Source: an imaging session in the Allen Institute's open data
# A motor cortex that followed the spout it was meant to steer

For nineteen minutes, neurons in a mouse's motor cortex were wired to a water spout, so that their activity drew it toward her mouth. The spout arrived on all 165 trials, and its travel time nearly halved. That looks like a skill being learned. Then, near the end, the mouse seemed to lose interest. For 80 seconds she did not lick, and the cortical activity that had accompanied each approach disappeared. The spout kept arriving, as fast as ever.

The explanation lies in how the cells were connected to the machine. This task usually hands the spout to a single neuron. Here it appears to have been shared across a large population, with about half of the cells pushing and half braking. The circuit had a strong, reliable pattern of activity on each trial, but the two halves carried it equally and cancelled each other. What remained was mostly measurement noise on a slowly rising baseline.

That makes the session an unplanned experiment. It shows what upper motor cortex does when a reward approaches in irregular steps that the animal hardly controls. Activity rises after the steps, bursts as the tongue is launched, and fades as the animal stops responding.

## The circuit and the task

The cells lay 125 micrometres below the surface of primary motor cortex, at the top of layer 2/3, in a ten-month-old female mouse. Excitatory neurons in this layer combine input from sensory cortex and thalamus, excite one another, and feed the deeper neurons that send commands to the brainstem and spinal cord. In this mouse they made jGCaMP8s, a protein that brightens when firing lets calcium into the cell.

A two-photon microscope measured 239 small regions about 19 times a second. I call them cells, although 25 were too small to be whole cell bodies, and all included a glow from the surrounding mesh of axons and dendrites. Sixty-three showed prominent calcium events of their own. Timings between cells and behaviour are good to about a tenth of a second.

On each trial the spout withdrew and the head-fixed mouse heard a cue. Whenever a signal computed from the cells, here called the drive, was above a threshold, the spout stepped closer, at a rate set by the drive. Eleven steps covered the six millimetres to the point where a lick released water. In the published single-neuron version, mice raise the chosen cell's activity within minutes while most of its neighbours change little (Daie and colleagues, 2026 preprint).

Tongue contacts and brain movement were recorded, along with two and a half minutes of rest beforehand. Pupil, running and body video were not available, and this mouse's earlier training is unknown.

## 1. Two opposed crowds of cells shared the spout

No single neuron accounted for the spout's movement. The rule was not stored with the recording, but it can be approximately recovered from the moments when the rig reported the drive above threshold. It behaves as a weighted sum, acting with a delay of about 0.45 seconds.

Of the 108 cells with a clear influence, 55 pushed the spout forward and 53 held it back. The most influential held about 2% of the total weight. The two halves of the session gave similar weights (correlation 0.7). In 97 of those 108 cells, the sign simply alternated down the experimenter's list of cells. That suggests the roles were assigned by rule, without regard to what each neuron did.

Such a sum is very noisy. Subtraction removes what the cells have in common, while the random errors of counting photons from each cell add up. About 65% of the recovered drive's variance was frame-to-frame flicker, the amount expected from independent noise in each cell. Another 15% was slow change over minutes. Less than 1% followed the events of the trial.

## 2. The circuit's main pattern cancelled itself

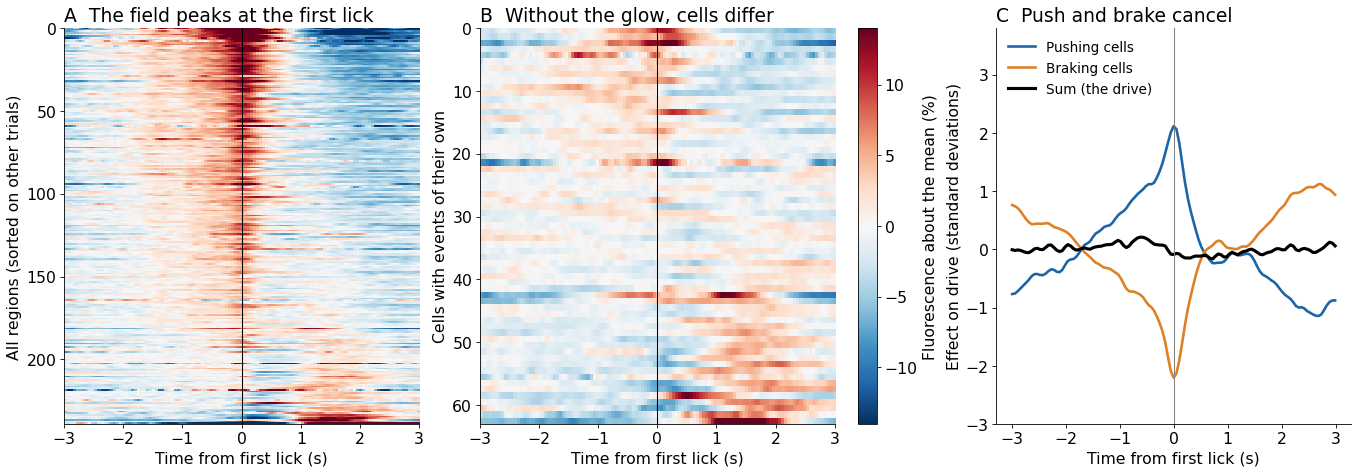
The tissue itself was far from indifferent to the task. Of the 239 cells, 176 were reliably brighter just before the first lick than during drinking, typically by 7% and at most by about 30%. Nearly all of these, 166, peaked within 0.3 seconds of the tongue's first contact (panel A). A minority of 23 did the opposite. Licking shifted the brain by a few micrometres, which can mimic activity, but 158 approach cells and 10 drinking cells remained with that movement allowed for.

Much of this uniformity probably belongs to the mesh, which pools the activity of many local and distant neurons. The preference for the approach was larger in regions without prominent events of their own than in the 63 with them, about 6% against 4%. With a rough estimate of the glow subtracted, those 63 were divided: about 20 preferred the approach and about as many preferred drinking (panel B). Cell bodies did share in the peak, as their large events were twice as frequent around the first lick as during drinking.

Almost none of this reached the spout. The approach cells were split evenly, 90 pushing and 86 braking, and the braking side cancelled 89% of the push (panel C). Given one image from the approach and one from drinking, a suitable combination of the cells told which was which 98% of the time, on trials it had not seen. The actual drive managed 55%, where guessing gives 50%.

Alternating signs cancel anything spread evenly over the two groups, whether it is glow from the mesh or the firing of neighbours that share inputs. To move this spout on purpose, the cortex would have had to favour one arbitrary set of neighbours over another. Other work suggests that this is hard. Monkeys adapt quickly to an interface that uses their existing patterns of joint activity, and poorly to one that demands new ones (Sadtler and colleagues, reviewed and modelled by Feulner and Clopath, 2021).

## 3. The spout sped up because the drive rose all the time

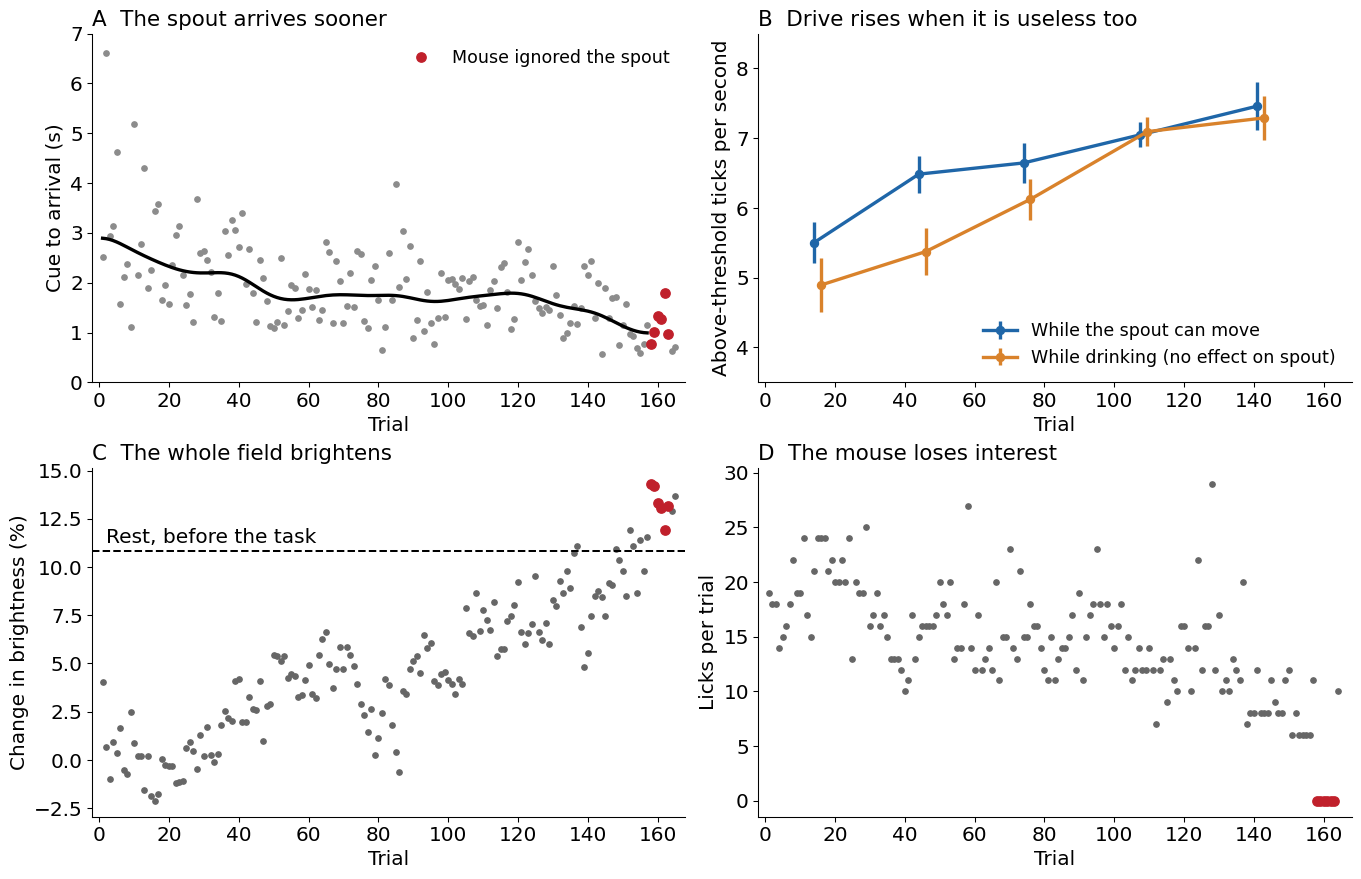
The median time from cue to arrival fell from 2.45 seconds in the first 30 trials to 1.32 seconds in the last 30 before the mouse paused (panel A). A brief warm-up had taken about 6 seconds a trial under the same stored thresholds, so the settings were probably eased, unrecorded, before the main run. Within the run, the cells' own signal closely predicted the slow changes in the rig's output (correlation 0.9), which argues against further adjustment.

A cortex that had learned to act on the cue should raise the drive when it counts. This one raised it throughout. The rig logged a tick, up to ten a second, whenever the drive was above threshold. Ticks rose from 5.5 to 7.5 a second while the spout could move. They rose from 4.9 to 7.3 during drinking, when they moved nothing (panel B).

The cue made little difference. In a simulation of the spout, the recovered drive delivered it in 1.92 seconds on average when started at the real cues, and in 2.00 seconds when started at random nearby times, a gap on the edge of chance. Activity from the rest period, before the task began, would also have delivered it in about 2 seconds.

Meanwhile the whole field brightened by 9% (panel C). The rise involved 230 of the 239 cells, and was similar in pushers and brakers, at 8.8% and 8.1%. Because the pushing weights totalled 10 to 15% more than the braking weights, a uniform brightening leaks through. It accounts for perhaps a third to a half of the climb in drive. The rest is no larger than arbitrary differences between cells would often produce.

The cause of the brightening is open. The focus drifted about three micrometres in step with it, but quick shifts of that size changed brightness by less than 1%. The field began the task about 10% dimmer than at rest, when it also lay a few micrometres to one side, and regained that level as licking waned (panels C and D). My guess is that it tracks falling arousal, through background firing or blood volume. Blood vessels are known to alter two-photon signals with behaviour, even for a fluorescent protein that does not sense activity (Yogesh and colleagues, 2025).

One result hints at some control. In trials 31 to 60, the drive favoured the cued period, delivering the simulated spout in 1.84 seconds against 2.15 from random starts. This was the best of five blocks of trials, so the evidence is modest, and the advantage was gone after about trial 90. The circuit may have briefly found some purchase on the spout, then lost it once water came without effort. A learned, continuous shift in activity also cannot be excluded.

## 4. Activity rose after the spout's steps

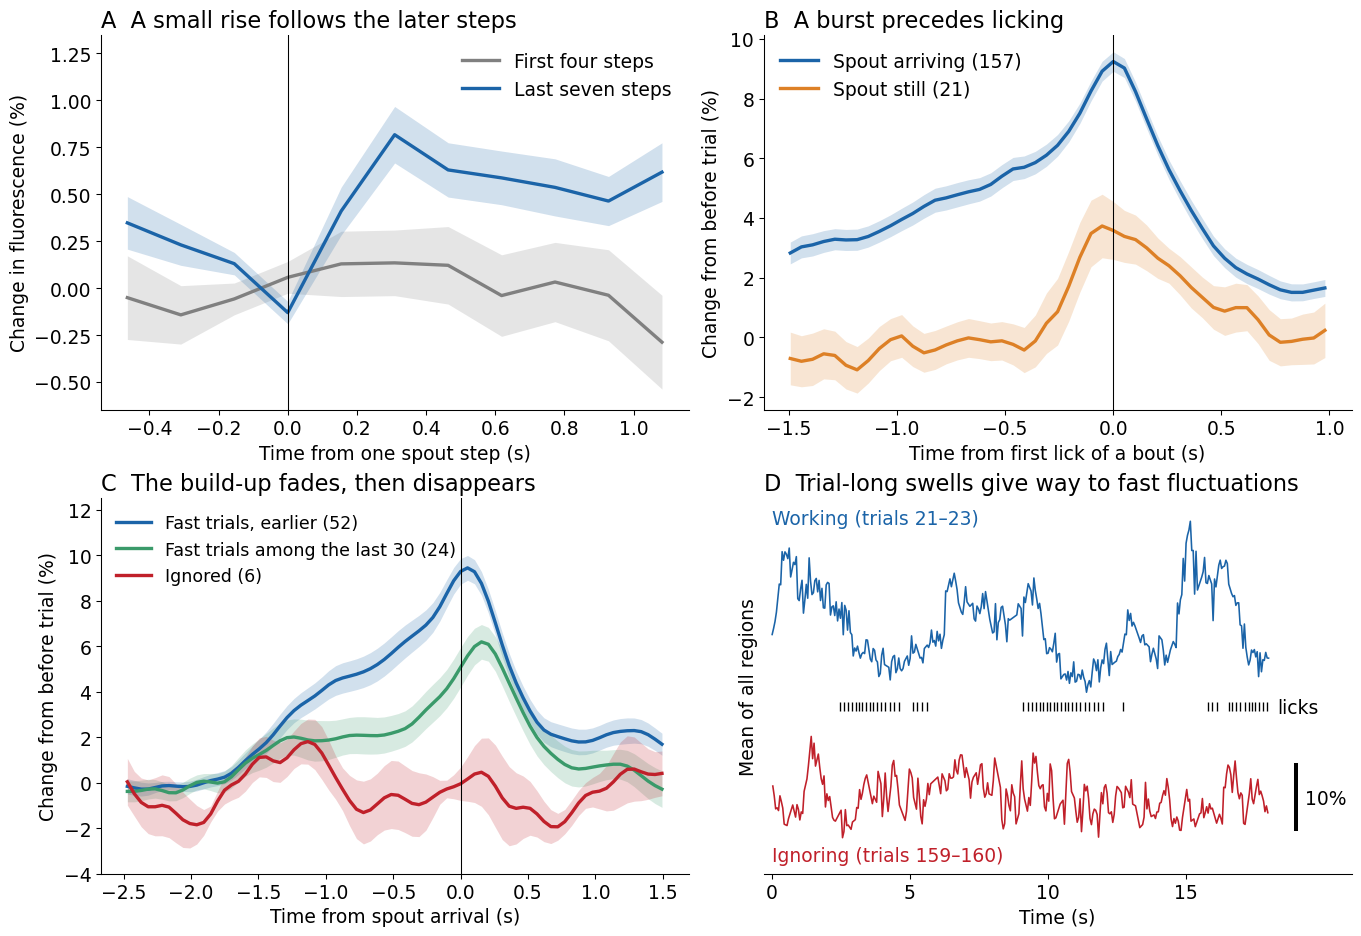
Because noise set much of their timing, the steps acted as nearly random probes of the circuit. Each of the last seven steps of an approach was followed by a rise of about 0.7% in the population's fluorescence (95% interval 0.4 to 1.0%), peaking after about 0.3 seconds (panel A). This was over and above the activity tied to the cue and the first lick. It was twice as large in regions without events of their own, so much of it probably arose in the mesh.

The first four steps, taken while the spout was still far away, added nothing detectable, although their effect is hard to separate from the cue's. Ticks that moved no spout were followed by a change of only 0.1%. The rise therefore seems to need real movement, and is not simply the tail of the activity that caused the step. The effect is small, however. The 89 steps that ended a pause, taken alone, gave an inconclusive 0.3%.

In 80% of approach cells, the spout's position predicted activity better than the time since the cue did. But position explained only about 3% of the population's fluctuations during an approach, and the time left until the first lick did as well. The build-up could therefore reflect either the nearing spout or preparation to lick. The mouse was ready for it. Her rewarded lick came a median of 83 milliseconds after arrival, and on 52 of 157 trials her tongue touched the spout before it had finished its journey.

Touch is one possible route. In the published apparatus, a pole on the spout signals its approach through the whiskers, and sensory cortex projects to the upper layers of motor cortex. The sound of the motor is another. Either way, the cortex could be registering the step itself or a movement that it provokes, including licks that fell short of the spout and went unrecorded.

## 5. A brief burst marked the start of licking

On top of the slow build-up, the population rose sharply in the last 0.3 seconds before the tongue made contact. It peaked at contact, about 9% above its level before the trial (panel B). Brain movement accounted for less than a tenth of that peak. Within 0.7 seconds about four-fifths of the rise had gone, although the mouse was still licking seven times a second.

The burst did not need an approaching spout. On 21 occasions the mouse stopped drinking for more than a second, then started again with the spout standing still. The population rose before 17 of these restarts, by 3.2% on average, and similar cells took part (correlation across cells 0.53). What was missing was the slow build-up.

The pooled activity of this patch of cortex therefore seems to carry two signals, one that grows as the reward nears and one tied to starting the action. Both subside while licking continues, although some individual cells are most active then. That fits the established view that brainstem circuits generate the licking rhythm while cortex helps to start and aim it. The recording cannot say whether the burst commands the tongue or a postural adjustment that goes with it.

## 6. As the mouse lost interest, the build-up faded and the cortex changed state

Her interest faded gradually. Licks per trial fell from about 20 in the first 30 trials to 7 in the last ten before the pause, and her delay in collecting the water doubled from 0.1 to 0.2 seconds. The build-up weakened while she was still drinking. On similarly fast trials, its size half a second before arrival fell from 5.9% earlier in the session to 2.3% in the last 30 trials before the pause (panel C).

Then came six trials without a lick. The spout arrived in a median of 1.14 seconds, yet there was neither a build-up nor a burst. The change around arrival was −0.2%, against 8.5% on the earlier fast trials and 4.8% on the late ones. Six trials are too few to tell whether a brief response to the cue survived. Still, the build-up does not seem to be an automatic response to a moving object. It goes with the animal being engaged, or with the movements she makes when she is.

The background changed as well. Swells lasting seconds gave way to fast fluctuations shared across the field (panel D). Their power between 2 and 5 cycles per second was 2.2 times the working average. None of 13 equally long working stretches exceeded 1.3 times, and the earlier rest period reached 1.7 times. Shaking is an unlikely cause, since 235 of the 239 regions brightened and dimmed together and measured brain movement fell to about a quarter of its working size. That stillness also argues that she really had stopped, and that the lick sensor had not merely failed.

In quiet waking, cortical neurons are known to alternate together between active and silent periods, with local inhibitory cells controlling the transitions (Zucca and colleagues, 2017). A slide into such a state as thirst was satisfied is the probable explanation here. It rests on a single episode, with no pupil measurement to confirm it. She collected one more reward before the recording ended.

## 7. Some neurons took part only in spells

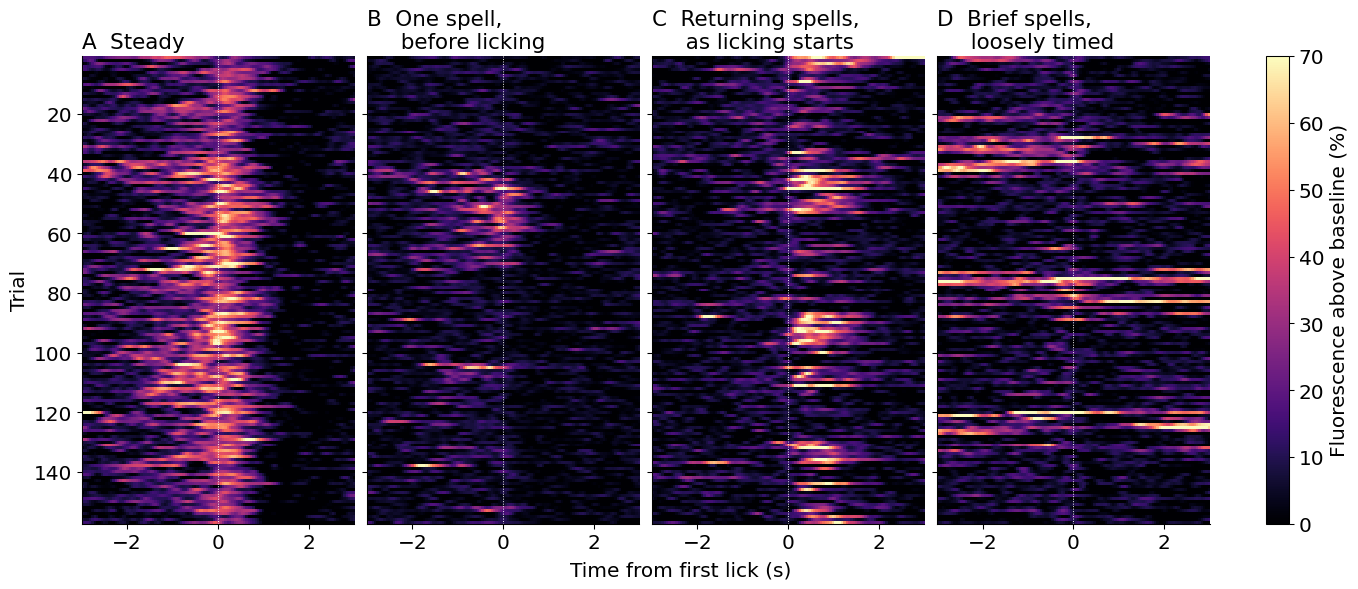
The population's pattern was stable: the cells' preferences for approach or drinking in the first 50 trials closely matched those in the last 50 (correlation 0.87). Some cells responded on almost every trial, like the one in panel A. A few behaved quite differently, joining for a run of trials and then dropping out.

One cell was active before the first lick from about trial 38 to trial 70, some three and a half minutes, and rarely otherwise (panel B). Another responded just as licking began, in spells of roughly 10 to 15 trials that returned about every five minutes (panel C). It kept the same timing within the trial each time it came back. A third had brief spells with little regard for the lick (panel D).

About nine of the 63 cells with prominent events clustered their active trials more than brain movement, lick count, trial length or slow drift could explain. Chance would give fewer than one. On average, a strong trial in one of these cells predicted further strong trials for about 45 seconds.

The spells did not all coincide, but neither were they independent. Some pairs came on together and others alternated, and one shared pattern held 34% of their slow variation, against 23% by chance. The cell in panel C followed the one in panel D by about 80 seconds in each of three cycles, though so few cycles could match by accident.

One guess is that inputs fix when in the trial a neuron can fire, while a slowly changing brain state raises the excitability of some cells and lowers that of others. Another is that the mouse cycled through postures or small movements, each with its own neurons. Either would give the circuit a changing supply of variations on which reward could act.

## What this session adds

In this one mouse, activity in upper motor cortex grew as a reward approached, burst at the start of licking, and faded as she disengaged. That pattern was spread across the field, much of it probably in the mesh between cell bodies, so an interface that subtracted one arbitrary half from the other heard little of it. Activity that builds as a brain-driven device nears its goal is easily taken for the command. Here it looks more like a response to the spout and preparation to drink, and the device ran just as well without it.

